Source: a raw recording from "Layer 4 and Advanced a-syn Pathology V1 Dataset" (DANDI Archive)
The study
Alpha-synuclein preformed fibrils, which seed Lewy-like aggregates, were injected into mouse primary visual cortex (V1), and neuronal calcium was imaged there in vivo months later. One set covers layer 4 (Scnn1a-Cre:GCaMP8s mice, 3-6 months); this one covers an advanced stage (Thy1-jRGECO1a mice, 11-13 months).

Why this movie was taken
It is one of many runs collected to follow V1 activity, here a spontaneous run with no stimulus stated, in live Thy1-jRGECO1a mouse 1226, 11 months after injection. The file does not say whether this mouse got fibrils or was a control. Two-photon imaging of jRGECO1a, a red calcium indicator in excitatory neurons that brightens when they fire; it does not label aggregates. Left: fluorescence, fixed contrast. Right: same field, dF/F above each pixel's 30th percentile in this clip, black 0% to white +116%; fine speckle is noise, embossed edges are tissue motion. The clip is 59.6 s of a longer run (raw frames 597-1196 of 3000, 10 Hz), 150 frames, 4 raw frames averaged into each (0.4 s), then smoothed in time and space, so brief events are blurred. Frames were rigidly aligned (shifts up to 13 px); bleaching was not corrected. Scale and depth not given; the picture may be rotated or mirrored.

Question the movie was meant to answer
What spontaneous calcium activity, if any, do V1 excitatory neurons show in this field, where and when, and how much apparent change is tissue motion or noise?

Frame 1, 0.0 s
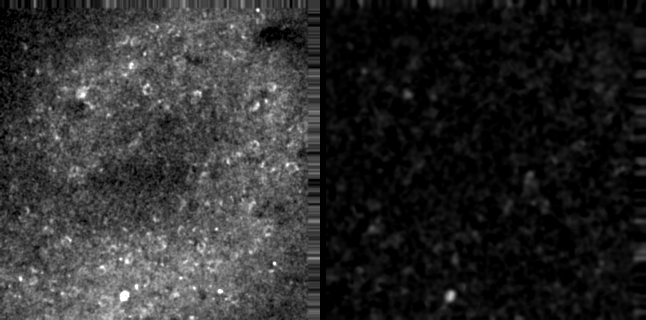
Excitatory neurons of mouse V1 fill this field, their cell bodies set in a haze of dendrites and axons that also express jRGECO1a. When such a neuron fires, voltage-gated channels admit calcium, which binds the indicator and brightens it; pumps and exchangers then remove the calcium, and in Thy1-jRGECO1a lines the signal halves in under 0.2 s after a visual response (PMC6181368), so brightness lasting seconds implies repeated firing. Many cell bodies appear as rings, as expected of an indicator carrying a nuclear export signal. The compact, steadily bright specks are more ambiguous: jRGECO1a accumulates in lysosomes in these lines (PMC6181368), and lipofuscin builds up in aging neurons, so brightness alone does not mean firing. The broad dim region in the middle is probably shadowed by an overlying vessel.

With no stimulus stated, the run probes activity driven by recurrent cortical input and brain state. Seeded alpha-synuclein could alter it, but this mouse's treatment is unknown and no aggregates are labelled.

At this moment the network is mostly quiet. One cell body below the dim region, also the brightest in raw fluorescence, stands clearly above its own baseline, so it is probably firing or still clearing calcium from a recent burst. A cell above the dim region and an elongated patch beside it are only weakly raised; the rest is close to noise.

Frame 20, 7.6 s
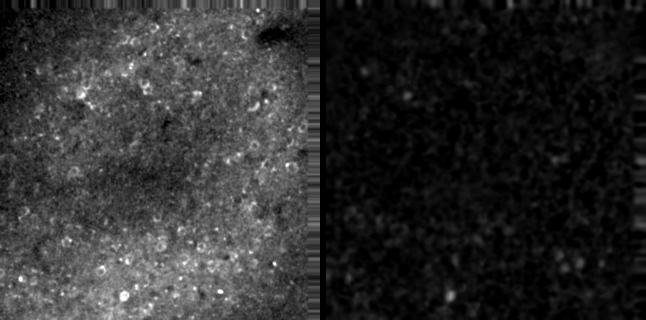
Single neurons fire briefly and at different times, with no field-wide calcium rise. The bright neuron below the dim region had dropped close to its baseline by 1.2 s, showing a dimmer ring in raw fluorescence, and rises again by 7.6 s, though less than before. Its neighbours did not brighten and dim with it, so tissue motion is an unlikely cause; this is probably two separate bursts, with calcium cleared between them. It also means this cell's brightness is not a fixed lysosomal or lipofuscin deposit.

A neuron on the flank opposite the brighter upper cells lights up clearly at 2.4 s and is nearly back by 4.0 s. A smaller spot beside it stays raised over several seconds, strongest around 5.2 s, perhaps from repeated firing or a process crossing the plane. The elongated patch seen at the start had gone by 1.2 s. Two adjacent cells in the lower part are now weakly raised, barely above noise.

Sparse, unsynchronised firing like this is common in awake superficial cortex, but brain state here is unknown.

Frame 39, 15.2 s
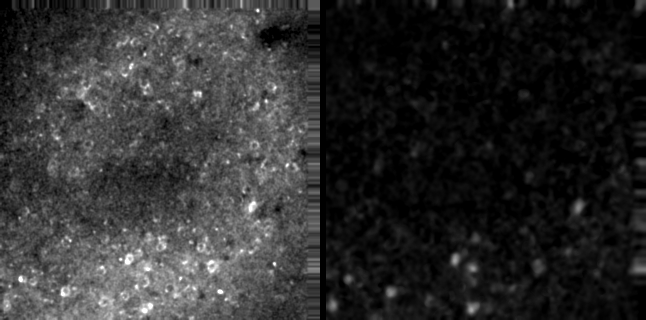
Several neurons below the dim region are now active together, the busiest moment so far. About seven cell bodies there, plus the brightest on the nearby flank, stand above baseline at 15.2 s. None was clearly raised at 14.0 s, so they switched on within about a second. Quiet cells lie between them and the surrounding haze does not rise, which suggests a scattered subset driven by shared input, not a wave or a neuropil-wide event. A slight depth shift could contribute, since some rings on the far side look fainter, but it would not readily brighten chosen cells among unchanged neighbours.

Before this, firing stayed sparse. The twice-active bright neuron cleared its calcium by 8.8 s and is still near baseline, so it is not part of this group. One flank cell flashed at 8.8 s. On the opposite flank, a neuron stayed raised from 11.2 to 12.8 s with close neighbours, probably from repeated spikes, and faded by 14.0 s.

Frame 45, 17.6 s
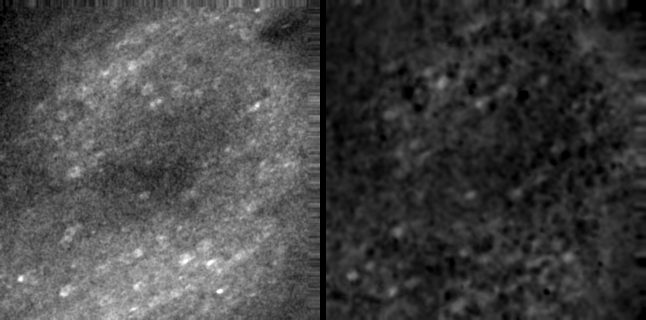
The neurons' shared activity was already fading before the tissue moved. From 15.2 to 16.4 s the group below the dim region dimmed as its calcium cleared, and so did the first flank cell. A second neuron further along that flank switched on at 15.6 s and was brightest at 16.0-16.4 s, while the cells around it stayed dark and sharp, so this was probably a genuine burst that joined late.

From 16.8 s the brain itself shifts. Rings blur into streaks across the whole field, familiar cells vanish together and leave dark holes in dF/F, and by 17.6 s partly different cell bodies are in view. That fits a sideways and depth movement, probably the animal moving, which rigid alignment cannot undo. The bright spots of 16.8-17.6 s therefore cannot be read as firing, nor the vanished cells as silenced. Movement and arousal often raise V1 activity in awake mice, so the diffuse dF/F rise could include neuropil calcium, but displacement alone could explain it.

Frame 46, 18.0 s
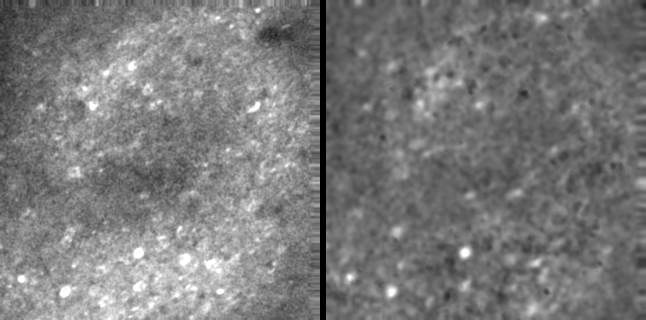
The cortex now probably enters a broad rise in calcium, the first field-wide one in this clip. In 0.4 s the haze of dendrites and axons climbs in dF/F from under 20% to roughly 50%, even in the shadowed middle, and raw fluorescence rises too. The holes left by displaced cells stay in nearly the same places, only paler, so the tissue is still offset but a further shift alone does not easily explain this step. That weakens my earlier view that displacement could account for the diffuse rise. However, the dark vessel-like gap, which should hold no neurons, brightens almost as much as the tissue around it, so part of this light comes from out of focus or from background.

Two neurons below the dim region, already faintly visible at 17.6 s, brighten sharply in place, so they are probably firing; many neighbours rise little beyond the haze. Bright spots among the upper cells, where the dark holes cluster, remain ambiguous.

Movement-linked arousal could drive such widespread input, as seen in other awake mice, but no behaviour is shown. A depth or optical change could still contribute.

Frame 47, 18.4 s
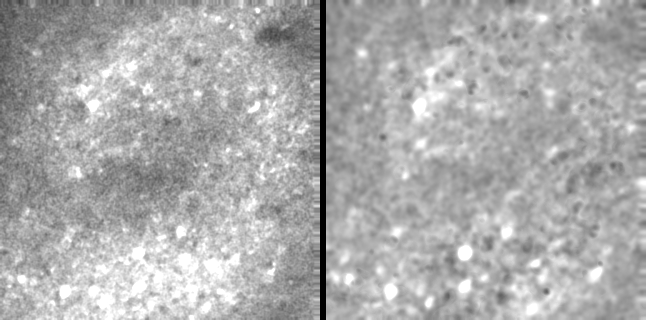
The field-wide rise is still growing and now recruits individual neurons on top of it. Within 0.4 s the haze climbs from roughly 50% to about 80% dF/F, while the dark holes stay in nearly the same places, which argues against a further tissue shift. Yet the added light is almost uniform: dim tissue gains nearly as much as bright tissue, and the dark vessel-like gap gains well over half as much. Calcium in dendrites and axons may therefore supply only part of it, with out-of-focus fluorescence from active tissue above or below, or another background, supplying the rest.

The two neurons already bright below the dim region swell to saturation. A neuron above and beside one of them, not distinct at 18.0 s, now stands out in both raw fluorescence and dF/F, and others nearby and toward the flank join. These are probably bursts driven by widespread excitatory input. Recruitment is uneven: many cells rise no more than the haze.

Among the upper cells, one brightens strongly, but its displaced surroundings keep it less certain. Two spots in the dim region fade into the haze as others appear nearby, so some local movement probably persists.

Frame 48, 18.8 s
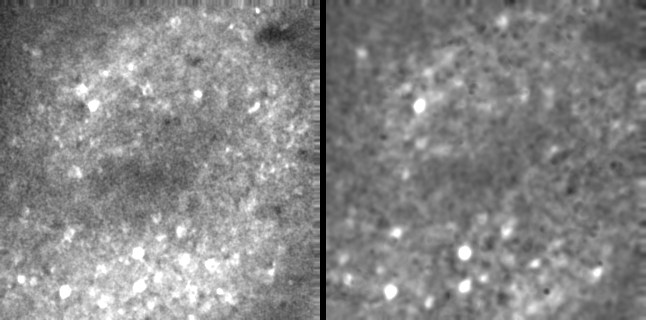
The field-wide rise has peaked near 18.4 s and is already reversing. In 0.4 s the haze of dendrites and axons falls from roughly 80% to about 55% dF/F, and raw fluorescence dims with it, in the dark vessel-like gap as well as in the tissue. Such a fall is plausible for calcium clearing once widespread input ends, since jRGECO1a signals usually decay within about a second, but the gap's dimming shows that background light is falling too.

The most active neurons outlast the haze. Two below the dim region, and a third beside one of them, remain near or at the top of the scale, so their bursts were probably stronger or are continuing; saturation hides any early decline. Several weaker neighbours and flank cells fade with the haze. The strongly bright upper cell stays in place with a sharper outline, making its firing more credible.

The tissue is also partly settling: cell outlines sharpen, many holes shrink or fill, and one becomes a cell body again. The remaining holes show recovery is incomplete.

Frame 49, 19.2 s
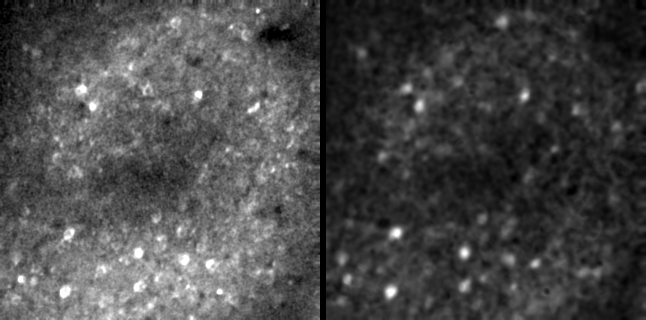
The field-wide calcium rise is nearly over, leaving a few neurons still loaded with calcium. In 0.4 s the haze of dendrites and axons falls from roughly 55% to about 20% dF/F, lowest in the shadowed middle, and the vessel-like gap is fully dark again. The haze lost about a third of its height in the previous step and nearly two thirds in this one. Calcium clearing alone should slow down rather than quicken, so the event was probably brief and its end has been blurred by frame averaging, with the returning focal plane and fading background light contributing.

Neurons now separate by how long they stay raised. Two below the dim region stay near the top of the scale and so may still be firing. A third is slightly smaller and dimmer, while the cell just below it fades sharply, as do several flank cells. The strong upper cell comes off saturation in place, as expected of a burst clearing.

Two other upper cells gain dF/F while the haze falls. They could be firing late, but both were already bright in raw fluorescence and cell rings are sharpening around them, so refocusing is equally plausible. The few remaining dark holes show that the tissue has largely resettled.

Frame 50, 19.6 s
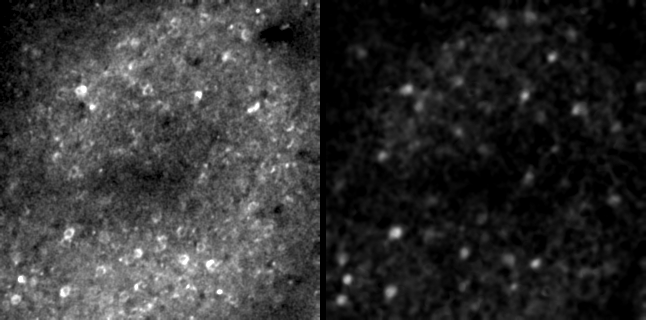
The field-wide calcium rise is over, and the cortex is returning to sparse, cell-by-cell activity. The haze of dendrites and axons falls from about 20% dF/F to near baseline, and many of the remaining dark holes fill as displaced cells come back toward their usual plane, although the ring pattern does not yet match its quiet state.

The burst neurons now clear their calcium too, lagging the haze. Of the two still near the top of the scale at 19.2 s, the one beside the dim region dims only slightly and the lower one drops clearly. The third falls to roughly half scale, and the strong upper cell fades sharply, so most of this firing has probably stopped.

Meanwhile a few other neurons rise against the falling haze: one among the upper cells, and one near the lower edge whose ring brightens in raw fluorescence. These are probably late bursts, since the haze around them is dimming, but the plane is still slightly off and cells lying just above or below it could appear brighter than usual. The brightening elongated patch on the flank is less certain for the same reason.

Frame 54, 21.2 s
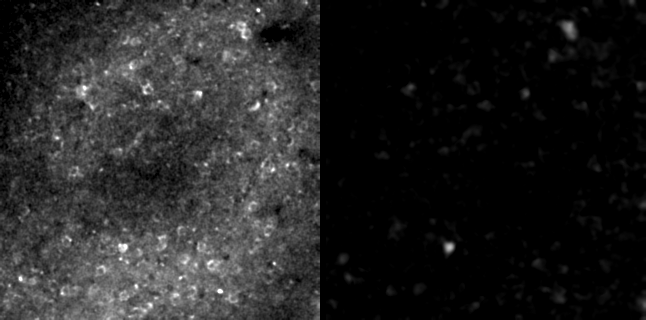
The cortex has fallen unusually quiet, and the burst neurons have cleared most of their calcium. The strongest of them, beside the dim region, drops sharply by 20.0 s and is nearly at baseline by 20.4 s, and the lower ones follow. The haze keeps sinking, and by 21.2 s most of the field is at or below its usual low level, with raw fluorescence dimmer too. This could be a lull in synaptic input after the shared event, but a small depth change could also contribute, since the elongated flank patch is now a crescent and some upper blobs look more ring-like.

Single neurons still fire independently. Two upper cells stay raised until 20.4-20.8 s, then fade. A neuron below the dim region, weak at 20.4 s, brightens abruptly by 20.8 s while its recently active neighbour fades in place, so this is probably a new burst, not a displaced cell. Near the dark vessel-like gap, a pair of rings brightens by 21.2 s. This may be firing, but it is less certain if the plane has shifted.

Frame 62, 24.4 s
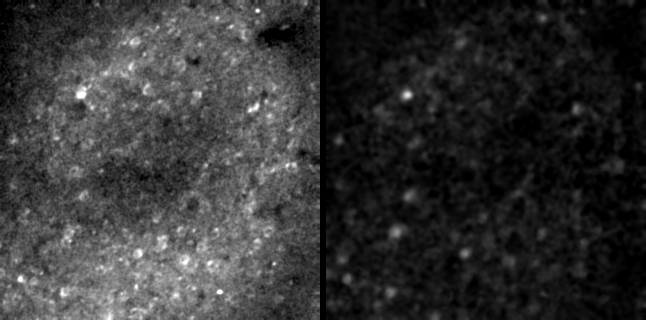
The cortex sinks into its deepest lull so far, then brightens again before its tissue moves. The neuron that fired below the dim region clears most of its calcium by 21.6 s. At 22.0-22.8 s the haze lies about 17-18% below its level in the first 15 s, by nearly the same fraction everywhere, with only weak spots left. Cell outlines stay sharp but dim by roughly half as much. Reduced synaptic input would explain the haze; the shared dimming suggests that depth, optics or blood absorption adds to it. In other V1 two-photon imaging, blood-related changes average only about 1% at running onset (PMC12119086), so they alone are an unlikely cause.

Between 23.2 and 24.0 s an upper neuron rises steeply to near the top of the scale, probably a burst, and it begins to dim by 24.4 s. The haze climbs through the same period, from its low at 22.4 s to about 5% above the early level by 24.4 s, a gain of over 20 points. Most of this recovery comes while the outlines are still in place and sharp, so it starts ahead of the movement and is not produced by it. By 24.4 s several cells on the nearby flank and below the dim region brighten too. Rings are now beginning to blur, so these late, weaker cells are uncertain.

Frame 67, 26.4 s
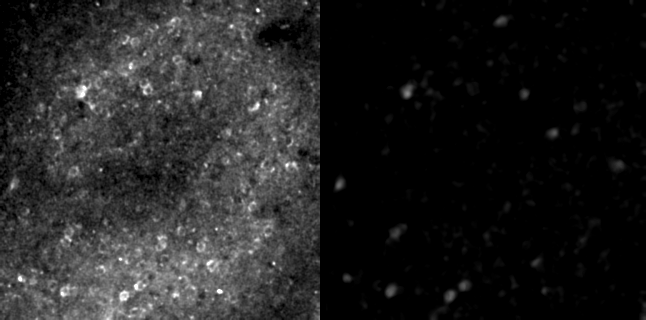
The cortex returns to staggered firing while its tissue sits off its usual plane and then settles. The ring pattern departs most from normal at 25.2-25.6 s and resembles that of 19-20 s, so a similar depth offset probably recurs. A neuron below the dim region brightens steeply to a peak around 24.8-25.2 s under this offset, as it was bright at 19.2 s, and it fades by 26.4 s as the usual ring beside it sharpens. It probably lies just off the normal plane, so its brightness mixes firing with displacement. The neuron near the lower edge is more secure: it peaks later, near 25.6 s, and it also lit at 15.6 s when the tissue was still.

A flank neuron joins at 25.2-25.6 s, another at the opposite edge peaks by 26.0 s, and two neighbouring lower cells appear in turn at 26.0 and 26.4 s. These staggered onsets probably reflect separate bursts. The upper neuron is less secure, dimming and rebrightening while a dark hole beside it shifts.

By 26.4 s the haze has sunk to about 9% below its level in the first 15 s, and most active cells dim with it. Outlines remain crisp, favouring waning synaptic input and calcium clearance, though the returning plane contributes.

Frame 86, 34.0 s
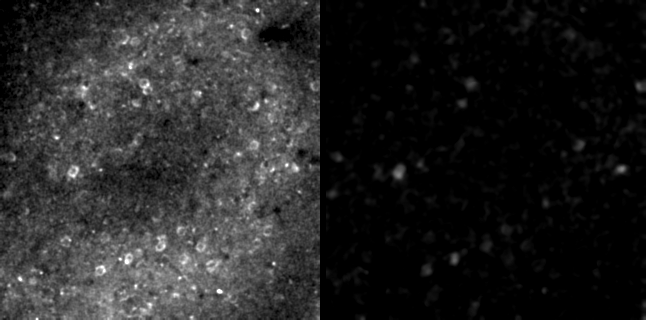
The cortex settles into sparse, rotating activity: individual neurons fire and clear in turn, with no field-wide calcium rise. The second of the two lower neighbours that appeared around 26.4 s is the same neuron that burst at 0.0 and 7.6 s; it now peaks strongly at 27.6-28.0 s, is partly cleared by 28.8 s and is dark by 30.4 s. Two or three flank cells flash together at 28.0 s. A loose group below the dim region rises weakly at 28.8 s, probably briefly sharing input.

At 30.4 s a flank neuron brightens near the top of the scale while a thin streak runs from it toward a diffuse patch, perhaps a calcium-filled dendrite in the plane. It is nearly back by 31.6 s, a general lull. A neighbour further out then rises, clearest at 32.8 s.

By 34.0 s a neuron beside the dim region, steady until now, brightens as a crisp ring around a dark nucleus, and two lower cells join. One of these was already raised at 28.8 s, so it probably burst twice. Cell outlines stay sharp and in place, so most of these changes are probably firing, not motion. The haze, however, stays about 5-10% below its level in the first 15 s and the ring pattern does not quite return to its early form, so a small lasting depth change is likely.

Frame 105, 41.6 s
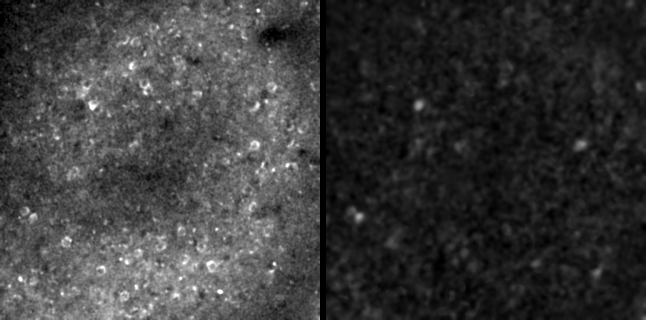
The cortex keeps firing sparsely, with the active neurons changing from moment to moment, and ends in a faint field-wide lift. The neuron beside the dim region, bright at 34.0 s, is weaker at 35.2 s and nearly at baseline by 36.4 s. Meanwhile a flank neuron lights up at 35.2 s, two lower cells at 36.4 s and an upper cell at 37.6 s, each dim again at the next moment shown.

Some neurons repeat. A lower cell raised at 34.0 s falls quiet, then brightens again by 39.2-40.4 s. At the field's edge, one of two touching neurons is bright at 37.6 s, fades, and returns at 40.4 s; by 41.6 s its partner is the brighter. Both rings are resolved, so this is probably separate bursting, perhaps from shared input.

Embossed crescents on the flank at 40.4 s look like local motion. By 41.6 s the haze rises slightly, far below the 18.4 s peak, possibly from weak input or a small depth change. An upper cell also brightens, but the dark hole beside it fills, so displacement may contribute.

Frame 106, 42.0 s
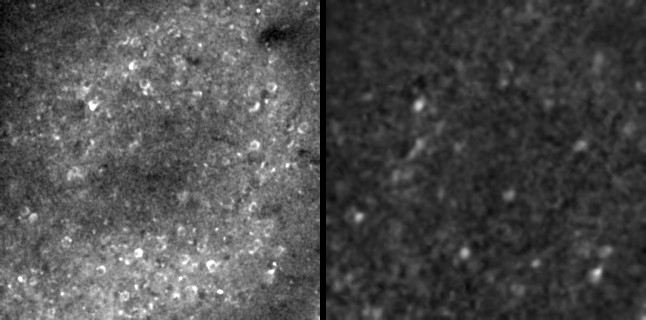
The cortex is probably entering another broad calcium rise, and a few neurons join it. Within 0.4 s the haze of dendrites and axons roughly doubles from its faint lift at 41.6 s, to around 20% dF/F, still far below the 18.4 s peak.

A neuron below the dim region goes from barely raised to clearly bright in both raw fluorescence and dF/F while several neighbouring rings hold their places, so it is probably bursting. It is one of the neurons that burst during the 18 s event. A cell inside the dim region also appears, and one near the lower corner strengthens. The neuron on the far flank dims instead, so recruitment is selective.

The tissue hardly moves this time: cell outlines stay sharp and in place, apart from small local changes near the upper cells, whose further brightening remains uncertain. Movement therefore does not account for this rise, which makes a real burst of shared input more credible. The dark vessel-like gap brightens too, though, so out-of-focus or background light again contributes.

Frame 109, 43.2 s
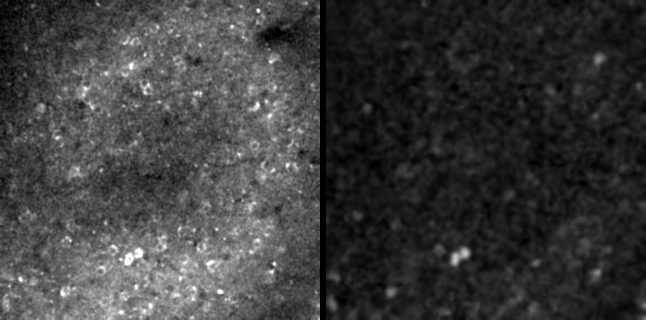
The broad calcium rise peaks and subsides, leaving a small cluster of excitatory neurons active below the dim region. The haze of dendrites and axons peaks near 24% dF/F at 42.4 s, then falls to about half of that by 43.2 s, so this rise was brief and weak beside the 18.4 s event. Several of the neurons lit at 42.4 s were also bright then, which suggests that the same subset answers when shared input arrives.

Within the cluster, neurons fire in sequence. The cell already bright at 42.0 s is strongest at 42.4-42.8 s; a weaker neighbour rises with it and then fades. A touching third neuron, which had fired alone at 34.0 and 39.2-40.4 s, is weak at 42.8 s and bright by 43.2 s in both raw fluorescence and dF/F, while the haze falls. Its late onset beside a cell that stays in place points to a separate burst.

A cell near the vessel-like gap also rises, then dims slightly. The dim-region cell peaks at 42.4 s and fades over about 0.8 s, in stable tissue, as expected of calcium clearing after a burst. The upper cell fades as well.

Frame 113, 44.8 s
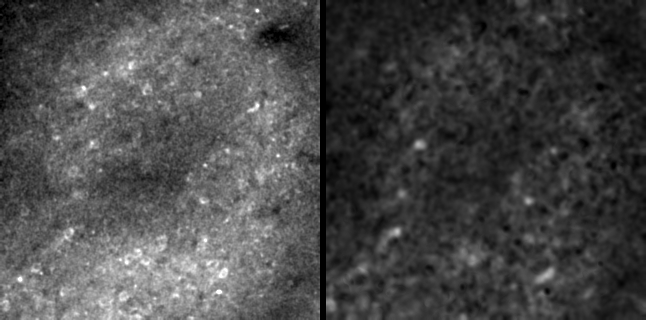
The neurons' firing sequence below the dim region runs to its end, then the tissue moves again as the haze rises. The touching neuron that joined last climbs to the top of the scale at 43.6-44.0 s, while its earlier partner keeps clearing calcium. Opposite changes in adjacent cells with crisp surroundings strongly support separate bursts. A few cells near the lower edge are also active, and one on the far flank brightens by 44.0 s, so firing is still sparse.

The late burster drops sharply by 44.4 s, probably from calcium clearance, though movement was beginning and may exaggerate its speed. By 44.8 s many rings have blurred or vanished, dark holes speckle dF/F, and the haze of dendrites and axons, which had stayed near 10%, has risen to roughly 20%. The new spots and elongated streaks could be displaced cells, so they are not secure firing. Haze and movement rise together here, unlike at 42 s, when the haze rose in nearly still tissue; arousal-linked input and a depth change are both possible.

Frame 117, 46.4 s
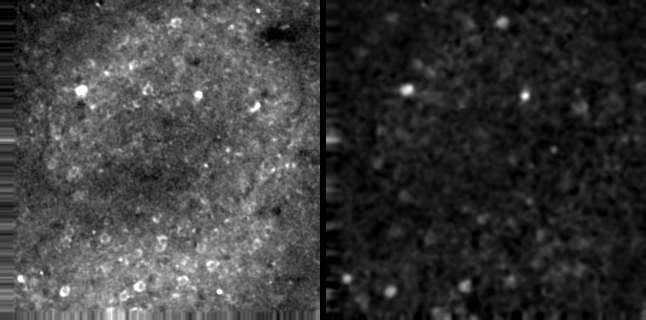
The neurons return to sparse firing after a movement bout, with two strong bursts near the upper part of the field. At 45.2 s the rings smear into parallel streaks, so most spots there are displaced tissue; by 46.0 s outlines are crisp again. The brightest spot in the dim region fades by 45.6 s, and the curved streak on the flank shrinks and is nearly gone by 46.4 s, supporting my earlier doubt that these were secure firing.

An upper flank neuron and another above the dim region, both fainter at 44.8 s, brighten in raw fluorescence by 45.6 s and stay bright at 46.4 s as the haze of dendrites and axons falls from about 23% dF/F at 45.2 s to about 12%. Neighbouring rings are sharp and unsaturated, so these are probably bursts. Both cells were also bright around 19-20 s, when the ring pattern was similarly offset, so a depth offset may exaggerate them. A few lower-edge cells also stand out, less strongly.

The blank, streaked borders show alignment is still correcting a sideways shift, so the falling haze does not require the tissue to return laterally; calcium clearance or refocusing could explain it.

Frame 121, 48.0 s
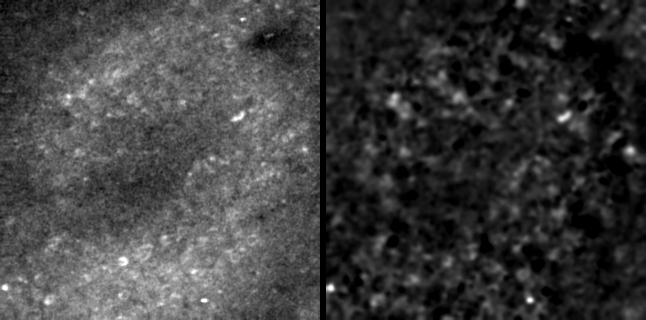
The excitatory neurons complete their bursts and hand over to one more before motion spoils the reading. The two upper bursters clear their calcium at 46.8 s and are close to baseline by 47.2 s, and the lower-edge cells fade with them. Rings around them stay sharp and the plane offset persists, which strengthens the case that these were genuine bursts. Meanwhile a neuron below the dim region, on the flank, switches on at 46.8 s, peaks at 47.2 s and is fading by 47.6 s, probably a separate burst.

At 47.6 s the haze of dendrites and axons rises modestly as outlines blur, again fitting either arousal-linked input or a depth change. By 48.0 s the whole picture has jumped by one uniform step that matches the correction being applied since 46 s, just as the alignment borders vanish. The jump is therefore lost alignment, not a new lurch of the brain, which was already in this position; the blurred rings still suggest some defocus. The brightest flank spot is a displaced, already bright structure, not new firing.

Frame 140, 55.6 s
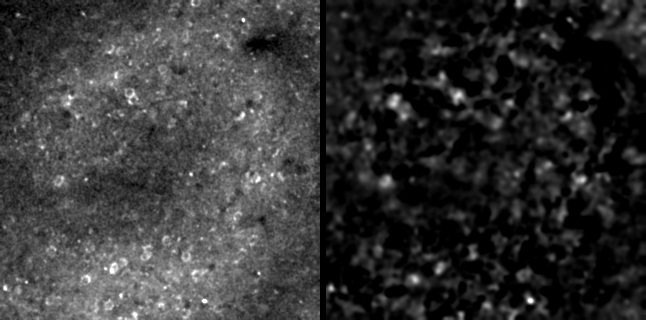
The excitatory neurons share a small rise near 49.6 s, then return to sparse firing that moves from cell to cell. The haze of dendrites and axons climbs about 9% from 48.8 to 49.6 s and falls back by 50.8 s; more cells are raised at its peak than at any later time in this stretch, including an upper flank neuron strongest at 50.0-50.4 s and two lower cells, all much dimmer by 52.0 s. Outlines sharpen meanwhile, so a changing plane may add to it.

At 52.4 s a ring at the flank edge of the dim region peaks and clears by about 54 s; it is the same neuron that burst at 34.0 s. Below the dim region, the touching neuron of the 43 s sequence fires alone at 53.2 s and again from about 55 s. On the opposite flank the neuron that flashed at 30.4 s rises from 52.8 s, saturates by 54.4 s and is about halfway down by 55.6 s. These cells change in place within a stable field, so they are probably separate bursts.

By contrast, the compact lower-edge spot and many dark holes persist from 48.0 s onward. The unaligned picture explains them, so a raised dF/F now signals firing only where a cell changes, and burst sizes are biased.

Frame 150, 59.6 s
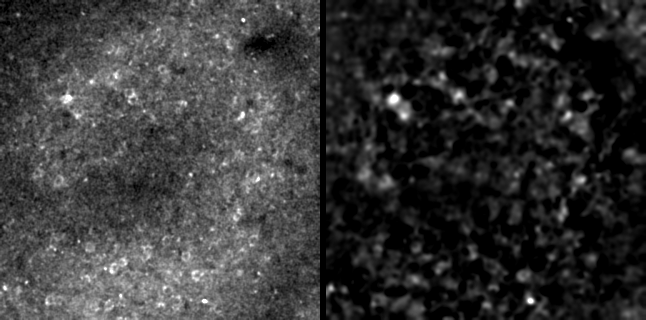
The excitatory neurons keep firing sparsely and in turn to the end of the clip, with no field-wide calcium rise. On the flank nearest the vessel-like gap, two neurons brighten by 56.4 s and peak together near 56.8 s, perhaps from shared input. Both are dimmer by 57.6 s and close to their earlier level by 58.4 s, as expected of calcium clearance after short bursts. Below the dim region, the neuron of the earlier touching pair is bright near 56.4 s and again near 58.0 s while its partner changes little. A cell right beside the gap is bright at 58.4-58.8 s and faded by 59.6 s. On the opposite flank, a neuron that had been only moderately raised saturates by 59.6 s and brightens sharply in raw fluorescence while its touching neighbour changes little, so it is probably bursting.

The compact lower-edge spot and most dark holes persist, as expected of a picture left unaligned with its baseline. The haze stays level to the last frame, so this firing rides on unchanged background input.

